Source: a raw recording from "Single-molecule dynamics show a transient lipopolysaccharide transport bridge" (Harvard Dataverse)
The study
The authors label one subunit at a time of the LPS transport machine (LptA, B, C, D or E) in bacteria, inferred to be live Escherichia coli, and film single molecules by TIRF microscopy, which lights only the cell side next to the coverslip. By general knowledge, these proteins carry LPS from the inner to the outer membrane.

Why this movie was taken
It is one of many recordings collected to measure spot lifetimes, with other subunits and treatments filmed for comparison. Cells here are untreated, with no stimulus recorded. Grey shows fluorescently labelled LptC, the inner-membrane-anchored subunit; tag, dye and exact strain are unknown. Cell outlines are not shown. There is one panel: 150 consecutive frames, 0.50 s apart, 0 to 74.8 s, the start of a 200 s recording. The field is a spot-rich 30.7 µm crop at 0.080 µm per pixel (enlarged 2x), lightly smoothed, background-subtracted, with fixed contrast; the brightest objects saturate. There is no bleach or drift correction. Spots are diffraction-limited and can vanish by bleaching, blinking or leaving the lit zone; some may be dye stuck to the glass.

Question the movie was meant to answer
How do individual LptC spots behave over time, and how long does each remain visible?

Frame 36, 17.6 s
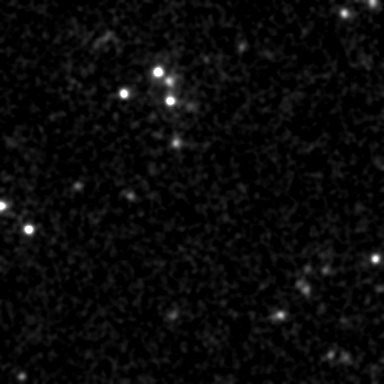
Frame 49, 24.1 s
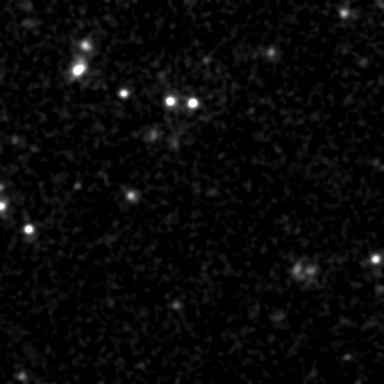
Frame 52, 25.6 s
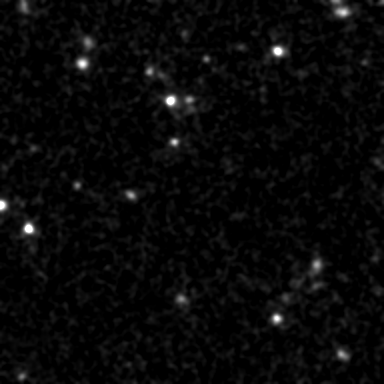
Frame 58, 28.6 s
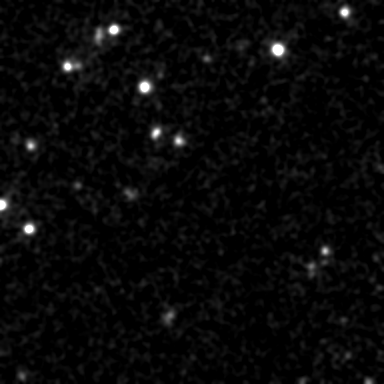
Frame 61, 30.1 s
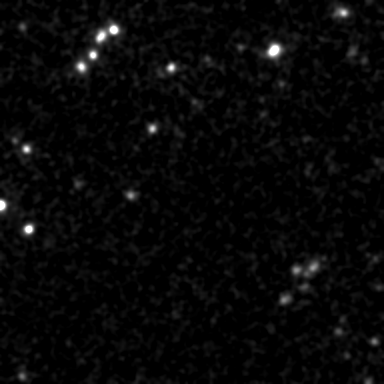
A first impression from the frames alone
LptC wanders, then stays at one place for nearly a minute. Before about 16 s the LptC spot here is dim and changes place by up to about 0.8 µm between views (8.0, 10.5, 11.5, 14.6 s). From about 16 s a spot stays at one site to the end, while other LptC comes and goes beside it. Most LptC holds elsewhere last 2 s or less and the longest in the upper-left rods is about 14 s. Inference: this may be a rare mature bridge, a binding class much longer-lived than the frequent brief contacts. The earlier mobile molecule need not be the same one, and dye stuck beside the cell could mimic the hold.

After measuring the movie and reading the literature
One LptC wanders, then stops for a minute
In one bacterium a moving spot of the LPS-transport protein LptC gives way to a spot that stays in one place for at least 59 seconds, to the end of the clip; what holds it is untested, and only 1 of 3 other LptC movies clearly showed such long stops beginning.

The tests that would decide the mechanism could not be run: there is no film without LptA, no second colour, no cell outline and no remainder of the 200 s recording. That a bridge holds this LptC is therefore untested. What can be settled is the event, one spot in one cell.

LptC is the inner-membrane foot of the LPS bridge; when it drifts it should be unbridged, when it stops it may have joined something anchored. In the upper-right cell a moving spot is seen in 19 of 20 frames before the hold, closes on one site over frames 30-32, and a spot then stays there in all 119 remaining frames, at least 59.5 s, at one brightness with no dark frame. Clean-frame jitter, about 25 nm in 82 chosen frames, matches a glass-side spot; over all frames it is 45-49 nm because neighbours overlap.

Is it the same molecule? Probably, but not shown. The moving spot is scarce after the hold starts (2 of 13 frames), yet 31% of later windows are as empty.

Is it in the cell? A control helps. All 10 on-cell LptC holds of at least 10 s with a dark site beforehand had another spot within 1 µm just before onset (3.2 expected), against 3 of 22 off-cell holds (1.3 expected). Glass dye mostly appears from nowhere; this spot did not. Long holds of at least 40 s are about six times denser on cells, but only 3 against 3 events. Stuck dye stays at about 0.13.

Is it a special class? Undecided. Two time constants fit on-cell LptC holds, but the fit predicting about 1.4 events this long includes this one. Without it, four movies expect 0.42 (0.05-2.5) and the three movies of its own date code 0.00 (0-0.25). Clear repeats with onset come from 1 of 3 other LptC movies (58 and 42 s). Bleaching truncates all values, and stalled or aggregated LptC would look identical.

Could processing have made it? Fixed contrast saturates overlaps and smoothing merges neighbours, which inflates brightness and jitter but not the unsaturated baseline spot. A static background cannot create an onset at frame 32. Cropping cuts the rod and the 150-frame excerpt censors the duration; the spot-rich crop may bias how often such holds are found. Averages were used only for the cell footprint.

The record shows that the file was taken for lifetimes. The paper could not be opened, so its treatment of such holds is unknown. The nearest paper opened says LPS extends bridge lifetime in cells (PMC12498426). My searches surfaced no open report of minute-long LptC holds. A real event of a known kind, with its mechanism open.

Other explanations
1. Dye or protein stuck to the glass at or under the cell (about 0.13). For: clean-frame jitter like glass; off-cell spots appear mid-movie and last as long (72, 54, 52 s). Against: it arrives by approach; the 10/10 versus 3/22 onset test; clean-onset holds of at least 40 s number 3 in 512 µm² on cells against 3 in 3263 µm² off, about 6-fold enriched, chance expectation about 0.5 on cells. Only six events, so enrichment is weak.
2. LptC arrested without a working bridge: stalled or empty complex, aggregate, pole trapping, tag-driven sticking (about 0.37). For: the site is at a rod end; one colour cannot report partners. Nothing measured excludes it.
3. A different molecule arrived while the mobile one left or bleached. It would still be an arrest, but 'wanders then stays' would be wrong. Not excluded: emptiness after onset is not unusual (31% of later windows).
4. Relay of many short visits (about 0.03). Against: no dark frame in 119.
5. Drift, saturation, repeated frames. Rejected: neighbouring glass spot steady within about 0.4 px, baseline unsaturated, all successive frames differ.

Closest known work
Nearest paper opened: PMC12498426 (passages). In vitro LptB2FGC study stating that in vivo LPS binding stabilises the bridge and extends its lifetime, citing Törk et al. 2023. Same: bridge lifetime is variable. Differs: no single-molecule tracks. Left as new: only this one filmed approach-then-hold of at least 59.5 s.
PMC10842706 (source paper, could not be opened): same data; probably contains the lifetime distribution.
PMC8727689 (opened at passages): title reports LPS-dependent Lpt complex stability after component degradation; bulk, not single molecules.
PMC11458178 (opened at passages): cites Törk et al. for LPS transport; spectroscopy.
PMC12738788 (opened at passages): structures; passages found say nothing on bridge lifetime.
PMC10794137 (opened, no match); PMC13742822 (short stub, no match).

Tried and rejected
My earlier statement that this hold is simply 'ordinary for the tail' is withdrawn: that fit contained the hold itself, a split track and movie-start spots. The a check refit failed numerically when data were left out and was replaced by a grid fit. The 19/20 to 2/13 contrast is not used as evidence of identity, because matched windows show it is weak. '5 on-cell against 5 off-cell holds' included split tracks and spots near the start; replaced by 3 against 3 with clean onset and hold-blanked mask. The P7 hold 'starting at frame 30' is a split track. 'All other LptC movies repeat it' narrowed to 1 of 3. Percentile scan and first density map merged sites; the peak-run scan split saturated glass spots; a check crashed on the pooled fit; first montage unreadable. Jitter cannot separate cell anchoring from glass.

